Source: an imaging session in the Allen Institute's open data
# The same picture, different cells: gaze and recent history in mouse visual cortex

Show a mouse the same photograph twice and its visual cortex may answer with different neurons. In the patch of cortex described here, part of that apparent fickleness could be traced to two causes. The first was where the eye pointed: a shift of three or four degrees could silence one cell and hand the picture to another. The second was how long ago the picture had last been seen, which these cells registered for minutes, although the task needed a memory of half a second.

The mouse also supplied an experiment of its own. After 38 minutes of work it stopped responding, while the pictures kept coming. The cortex changed far less than the behaviour did.

## The circuit and the task

The 130 cells were excitatory neurons 175 micrometres deep in the primary visual cortex (V1) of a four-month-old male mouse. This is layer 2/3, where neurons combine input from the thalamus and layer 4 and pass the result to higher visual areas. Each cell looks at a small region of the retina, its receptive field. The cells carried the calcium indicator GCaMP6f, which brightens when they fire, and were imaged 31 times a second. Response sizes below are percentage rises in fluorescence, after removing the glow of the surrounding axons and dendrites (the neuropil). An "event" is a detectable calcium transient, probably most often a burst of spikes; many single spikes go unseen.

The head-fixed mouse was free to run on a disc. One of eight natural pictures flashed for 250 ms, every 750 ms, and licking within 750 ms of a change of picture earned water. Occasionally a flash was left out. These were not the pictures the mouse had trained on, but it had met them in four earlier sessions, so they were neither new nor long familiar. Five minutes of grey screen came before and after the hour-long task, and a short film ended the session.

Unless another study is named, every number comes from this one session. Angles rest on an assumed eye size and are approximate.

## The mouse quit while wide awake

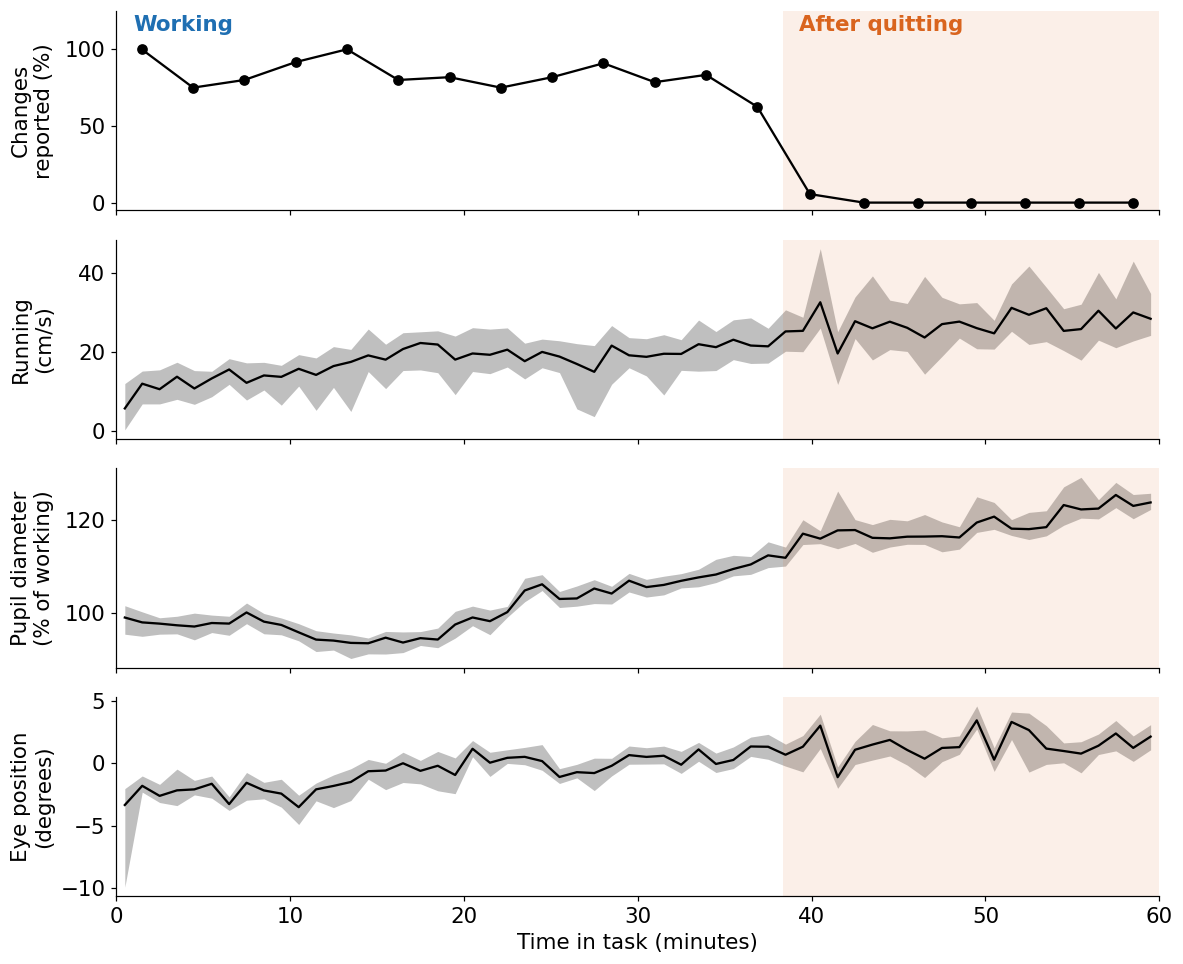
For 38 minutes the mouse reported 113 of 138 changes (82%), typically licking after 0.46 s. It licked on 4 of 18 sham changes, and cut short over half of its trials by licking too early. Then, having drunk about 0.8 ml, it reported just one of the remaining 128 changes.

It was not drowsy. Median running speed rose from 17 to 27 cm/s, and the pupil was 20% wider after quitting than before. Both had been climbing long before the licking stopped (the figure shows each minute's median and middle half). Satiety is the simplest guess at the cause. Other mice, too, disengage at high arousal as well as at low (Hulsey et al., 2024, Cell Reports).

The eye moved in a sawtooth. It made 8.6 saccades, or rapid jumps, per minute, with a median size of 3.3 degrees. Three quarters went in the same horizontal direction, and 91% of those came as the mouse sped up. Between jumps the eye slid back at about 0.2 degrees per second. Over the hour its typical position crept nearly 4 degrees in the direction of the jumps. A picture fixed on the screen was therefore never fixed on the retina.

## A few cells answer each picture, in a consistent order

The median cell produced 0.7 events per minute, with a typical event reaching 26% above baseline. Seven cells supplied half of all detected activity. A repeated flash set off events in one of the 130 cells on average, and in none at all 46% of the time. A changed picture recruited 3.4 cells.

About half of the cells showed some preference among the pictures, but only 31 had a clear response to the onset of one. Of these, 24 answered only one of the eight, giving 40 pairings of cell and picture. Even these cells usually stayed quiet. Their best picture drew an event on a median of 9% of flashes, and only three cells fired on more than half. Events alone were still enough to identify the picture on 54% of held-out single flashes, against 12% by chance. Weaker fluorescence signals, some perhaps from the neuropil, raised this to 72%.

The onset responses reached half height at a median of 136 ms, most between 80 and 180 ms. Each cell kept its place in that order across separate halves of the trials (rank correlation 0.93), though differences in calcium handling may contribute. Nine cells responded after a particular picture vanished, about 45 to 205 ms later. The most active cell of all fired mainly late in the grey gap, about 630 ms after onset.

Omitted flashes produced no population burst. Only one cell was strongly recruited, on 24% of omissions against 3% of repeats. It was also busy during the long grey periods, so it may simply prefer a blank screen. Earlier work likewise found omission signals prominent in VIP interneurons, a class of inhibitory cell, and not in excitatory cells (Garrett et al., 2020, eLife).

Many of the quiet cells could be driven by something else. The film doubled the event rate relative to the end of the task, a rise that faster running did not explain, and drove 36 cells to repeatable peaks above 10%. Only five of those were among the 31 picture cells. The likely explanation is narrow tuning combined with a high firing threshold: eight pictures seldom contain what a given cell needs.

## A few degrees of gaze can decide which cell responds

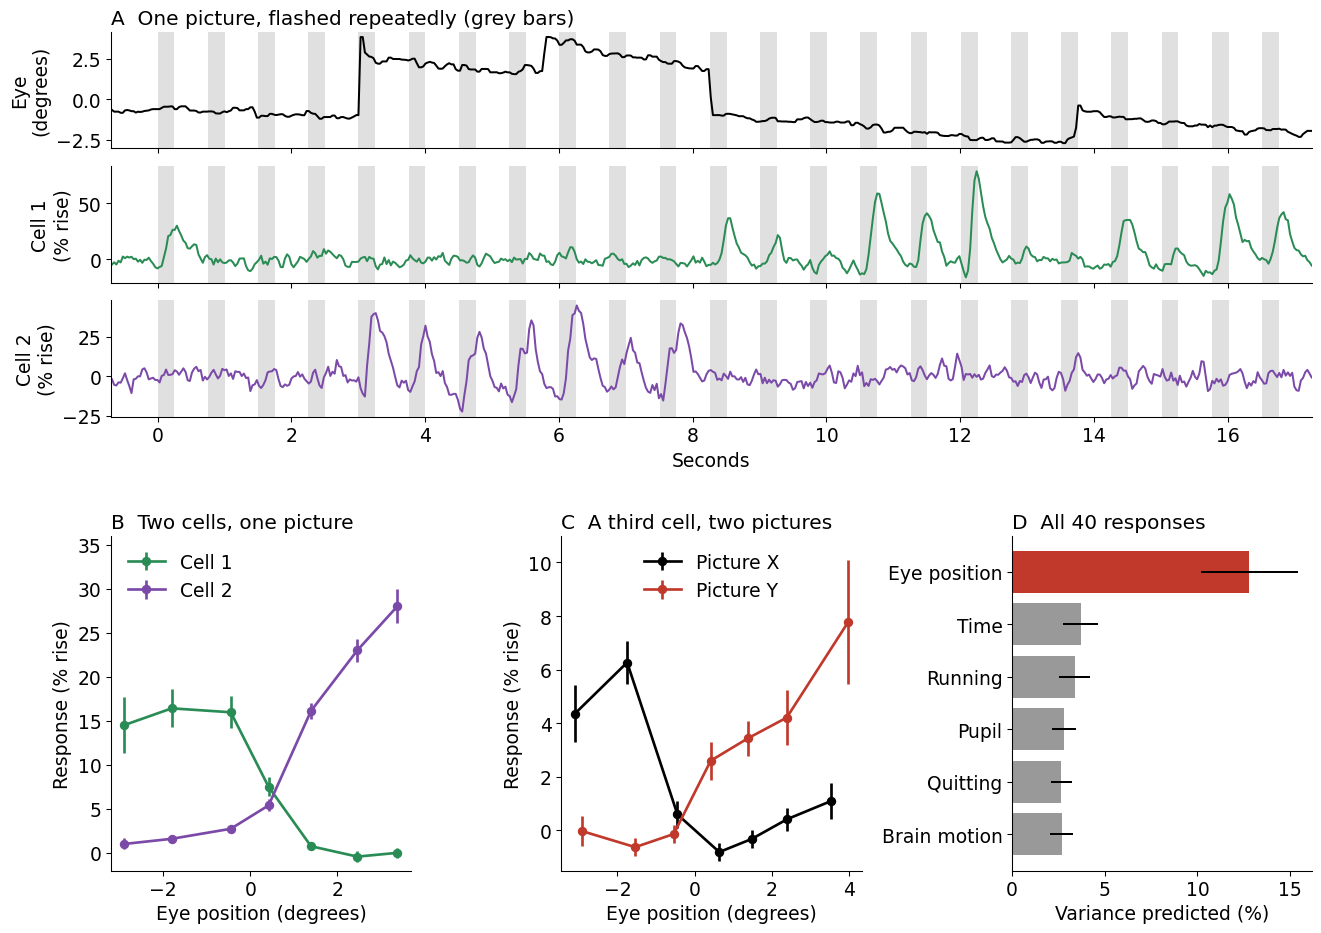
Panel A shows the clearest example. One picture repeats throughout. When the eye jumps, cell 2 starts answering every flash. When the eye jumps back, cell 2 stops and cell 1 takes over. Across the session, a difference of about 4 degrees raised cell 2's chance of an event from 2% to 55% and cut cell 1's from 35% to 1%. Panel B shows the corresponding response sizes.

Milder versions were common. Between two eye positions only 3.3 degrees apart, 12 of the 40 responses more than doubled and 14 fell by more than half, where chance would give about eight in all. Their average hardly moved, from 6.1% to 6.5%. Gaze redistributed activity among the cells and left the total about the same.

Eye position travels with running and arousal, but those were much poorer explanations (panel D). On held-out runs of a picture, horizontal eye position predicted on average 13% of the flash-to-flash variance in response: under a tenth for the typical response, and 75% in the best case. Elapsed time, running, pupil size, quitting and brain motion each predicted 3 to 4%. With all the other factors accounted for, eye position still added 7 percentage points, and none of the others added more than about half a point. In at least half of the responses the dependence held within single runs of a picture, which slow drift of the microscope cannot explain.

At least three cells even changed which picture they preferred. The one in panel C responded to picture X and ignored picture Y at one eye position, then did the reverse about 6 degrees away. A signal that merely turned the cell up or down with gaze could not do that. The probable mechanism is that the eye slides edges and patches across the light- and dark-preferring parts of the receptive field, and the firing threshold turns a modest change of input into an on-off switch. Receptive fields were not mapped, so this remains an inference.

Not every cell was so particular. For the cell with the largest response, eye position alone predicted essentially none of the variance. Position-sensitive and position-tolerant neurons shared the same patch, reminiscent of classical simple and complex cells.

## The cells remember a picture for minutes

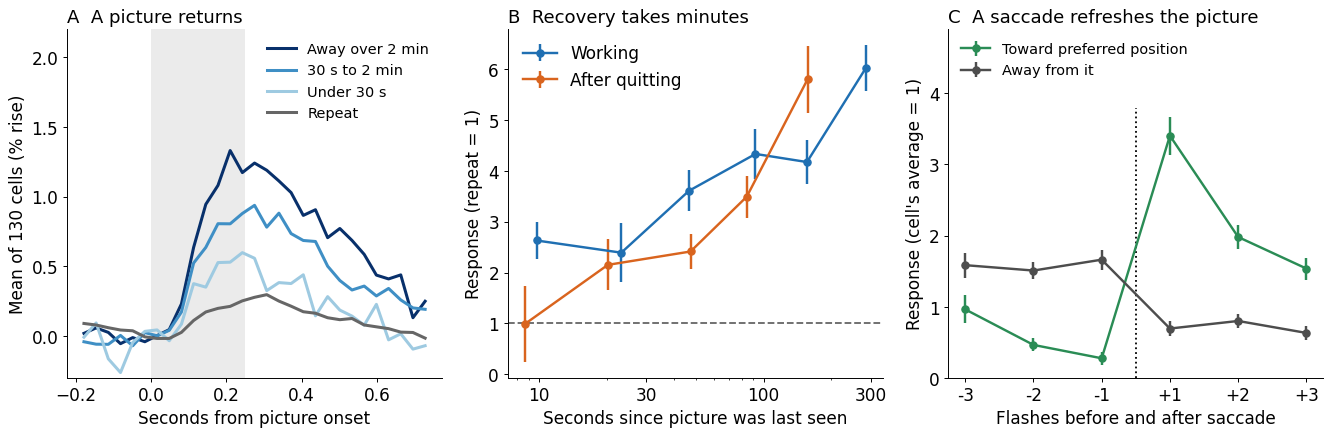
A changed picture evoked 3.7 times the population response of a well-repeated one, and the response had dropped to the repeat level by the very next flash. Such adaptation is the standard result in this task. It has been modelled as synaptic depression that recovers with a time constant of 1.5 s (Hu et al., 2021, PLoS Computational Biology). Something fast was at work here too. One omitted flash roughly doubled the response to the next, and the working mouse licked to 38% of those flashes, against 11% of ordinary repeats.

But recovery in seconds predicts that all changes should look alike, because a returning picture had always been away for at least 8 s. They did not (panels A and B). A picture that returned within 15 s evoked only about twice the repeat response. After 30 to 60 s away it evoked 3.0 times, after one to two minutes 4.0 times, and after more than four minutes five to six times. Only 17 absences were that long, too few to show where recovery ends.

Across 264 returns the rank correlation between absence and response was 0.43, higher than in any of 5,000 shuffles. The trend was positive for all eight pictures and held both before and after the mouse quit. Accounting for the preceding picture, time in the session, eye position, pupil and running reduced its slope by only a tenth. It did not appear in the flash just before the change, so it was not a slow swing in general excitability. The neuropil showed it too, rising from 1.4 to 2.8 times its repeat response, so it was not the quirk of a few bright cells.

Much of the "change response" in this circuit therefore reflected how long the picture had been absent. The trace was specific to that picture and outlasted several others, though longer absences also held more intervening pictures, which may have helped to erase it. Stimulus-specific effects lasting minutes are known in monkey V1 (Peter et al., 2021, Cell Reports). Slowly recovering excitatory synapses, or inhibition that builds up against recently active cells, could produce them. This recording cannot choose between these, or say whether the trace arises in V1 or is inherited.

The mouse gained nothing evident from the larger signal. While working, it reported 79% of changes after absences under 30 s, 88% after intermediate ones and 76% after absences over two minutes, and its reaction time did not vary with absence. It had little room to improve, however. On 13 of its 25 misses it licked within 1.5 s, just too late for water, and counting these it noticed about 90% of changes at every absence. Eight of the other 12 misses involved one picture, so they cannot show whether weak responses in this patch led to errors.

## A saccade makes an old picture partly new

Adaptation and gaze interacted (panel C above). Across 380 saccades made while a picture was repeating, the population response to the next flash was twice the response to the previous one. That is about half the size of the response to a real change.

When a jump carried the eye from a poor position for a cell to a much better one, judged from other trials, the cell's response leapt from 0.3 to 3.4 times its average. It then sank to 2.0 and 1.5 over the next two flashes. The opposite jumps cut the response from 1.7 to 0.7. Overall, the first flash after a saccade evoked 1.7 times what the new eye position alone predicted, and 36 of the 40 responses showed an excess.

The natural reading is that a saccade moves the picture onto rested inputs, which then adapt in turn. That is probably not the whole story. On a plain grey screen, 75 saccades were followed by 3.6 times the usual event rate, or twice the rate of the preceding second. Twenty cells responded significantly, although one supplied about half of the rise. Bursts of running without a saccade had no such effect. V1 is known to receive a non-visual saccade signal from the pulvinar nucleus of the thalamus (Miura and Scanziani, 2022, Nature). Here the screen's edges sweeping over the retina could also contribute.

Either way, a reader of these cells must tell a changed world from a moved eye. The mouse licked after 8 of 44 repeats that closely followed a saccade, against 10% of other repeats. That is too few to say whether it was fooled.

## Quitting left most of the visual signal in place

In the last 20 minutes, when the mouse reported nothing, changes still evoked 3.2 times the session's average repeat response, compared with 4.1 times while it worked. The cells identified the new picture on 81% of changes, down from 94%. For repeats, accuracy went only from 72% to 69%. The behaviour therefore probably failed downstream of this circuit, in motivation or decision.

The change response did fall, by 20 to 25%, and it is tempting to call that lost attention. Part of it has a more mechanical cause. Premature licks postpone the next change, so when the mouse stopped licking, changes came faster. A returning picture's median absence shortened from 89 to 55 s, leaving the cells less time to recover. Allowing for this halved the drop, to 11% with a standard error of 8%. It explained less of the decline in the neuropil response and in the number of cells recruited, each of which remained about a fifth lower.

Some real loss is likely, but it may reflect gradual habituation or rising arousal. The change response showed no clear step at quitting. The neuropil's response to repeats had already fallen by a third while the mouse worked, and fell no further afterwards.

Individual cells changed more than the population did. Of the 40 responses, 12 weakened significantly after quitting and 6 strengthened. Each cell's gaze preference, measured while the mouse was still working, predicted the direction of all 18 shifts. A stricter estimate, using only eye movements within runs of a picture, predicted 14.

Gaze predicted the size of the shifts poorly, however. Most of the difference remained at matched eye positions, where one cell still fell from an 11% response to 1%. The imaged field also slid about a cell's width over the hour, so a slow change of focus cannot be excluded. Gaze seems to have steered the turnover without fully explaining it. Behavioural state is known to contribute to apparent drift in visual codes (Sadeh and Clopath, 2022, eLife). This session suggests that slowly creeping gaze can be one route.

## The circuit goes briefly quiet as the mouse stops to drink

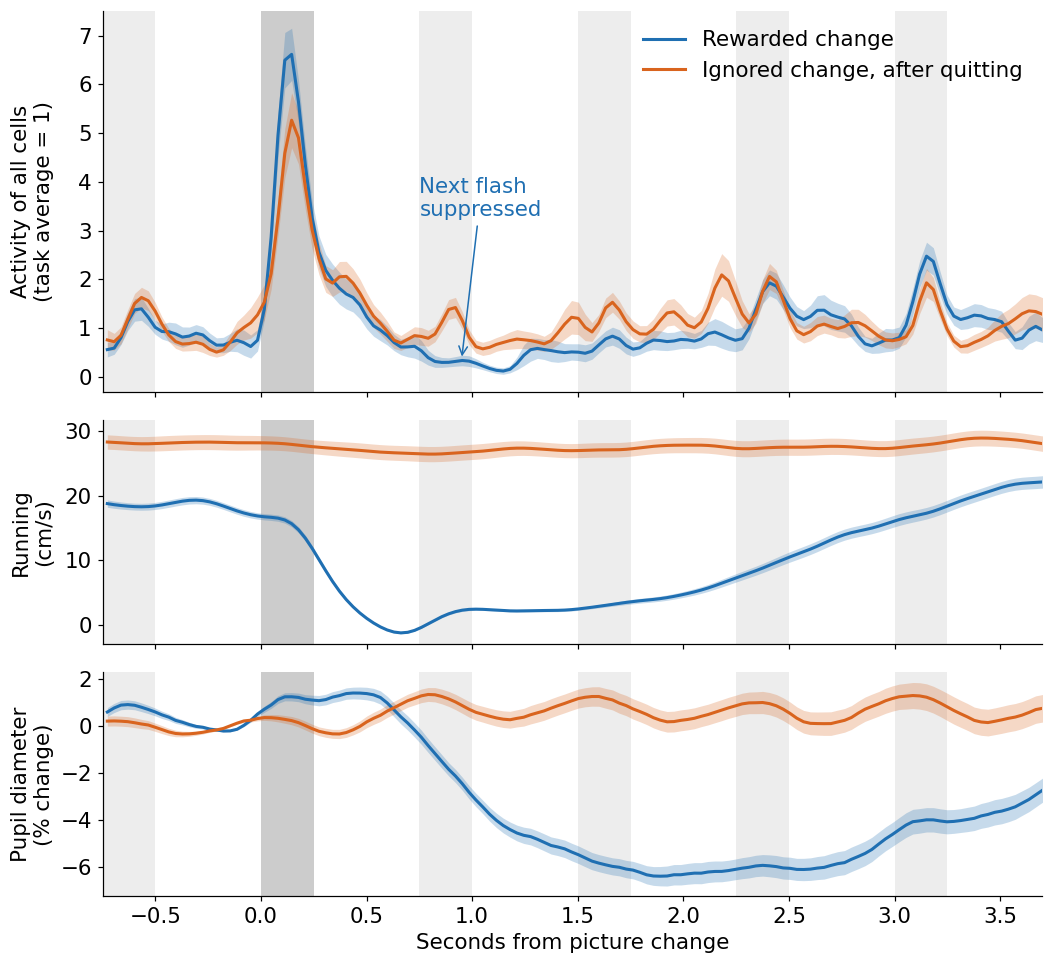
The sharpest effect of behaviour was brief. After a rewarded change the mouse stopped running, and its pupil narrowed by 6% over about two seconds. The next flash evoked only 29% of the event activity that it evoked after an ignored change (95% interval 13 to 56%). The flash after that evoked 53%, and the third was back to normal. On the first of these flashes the cells identified the picture only 45% of the time, against 72% after ignored changes. All four of the strongest picture cells were suppressed, and so, more mildly, was the neuropil.

Adaptation to the change is unlikely to explain this. After the working mouse's unrewarded misses, which on average evoked just as large a change response, the next flash was about normal, although these trials were few. Nor was standing still enough. On 76 flashes that found the mouse stationary after an unrewarded lick, activity was, if anything, higher than usual. Abrupt braking may matter: on the 27 of these where it had just halted from a run, without a saccade, activity was about half the usual level, with a wide uncertainty.

A plausible guess is that halting and receiving water briefly inhibit the circuit, or withdraw some drive from it, so that cells close to threshold fall silent. The dip did not last as long as the drink: by the third flash the cells had recovered, while the mouse was still licking and its pupil was at its narrowest. Reward, the start of licking and braking came together, though, and small movements of the brain in depth could not be measured.

## What this patch of cortex reports

These neurons behaved as if they signalled which features lay on their small piece of retina, weighted by how long it had been since the picture was last seen. Both properties persisted whether or not the mouse used the information. Because running was tied to eye position, and licking set the pace of the changes, the animal's behaviour also reached the cortex by altering what it saw. Some of what looked like noise, drift or fading attention was an orderly response to an input that had changed. Whether the minutes-long trace is especially strong for recently introduced pictures, as these were, is a question that one session cannot answer.

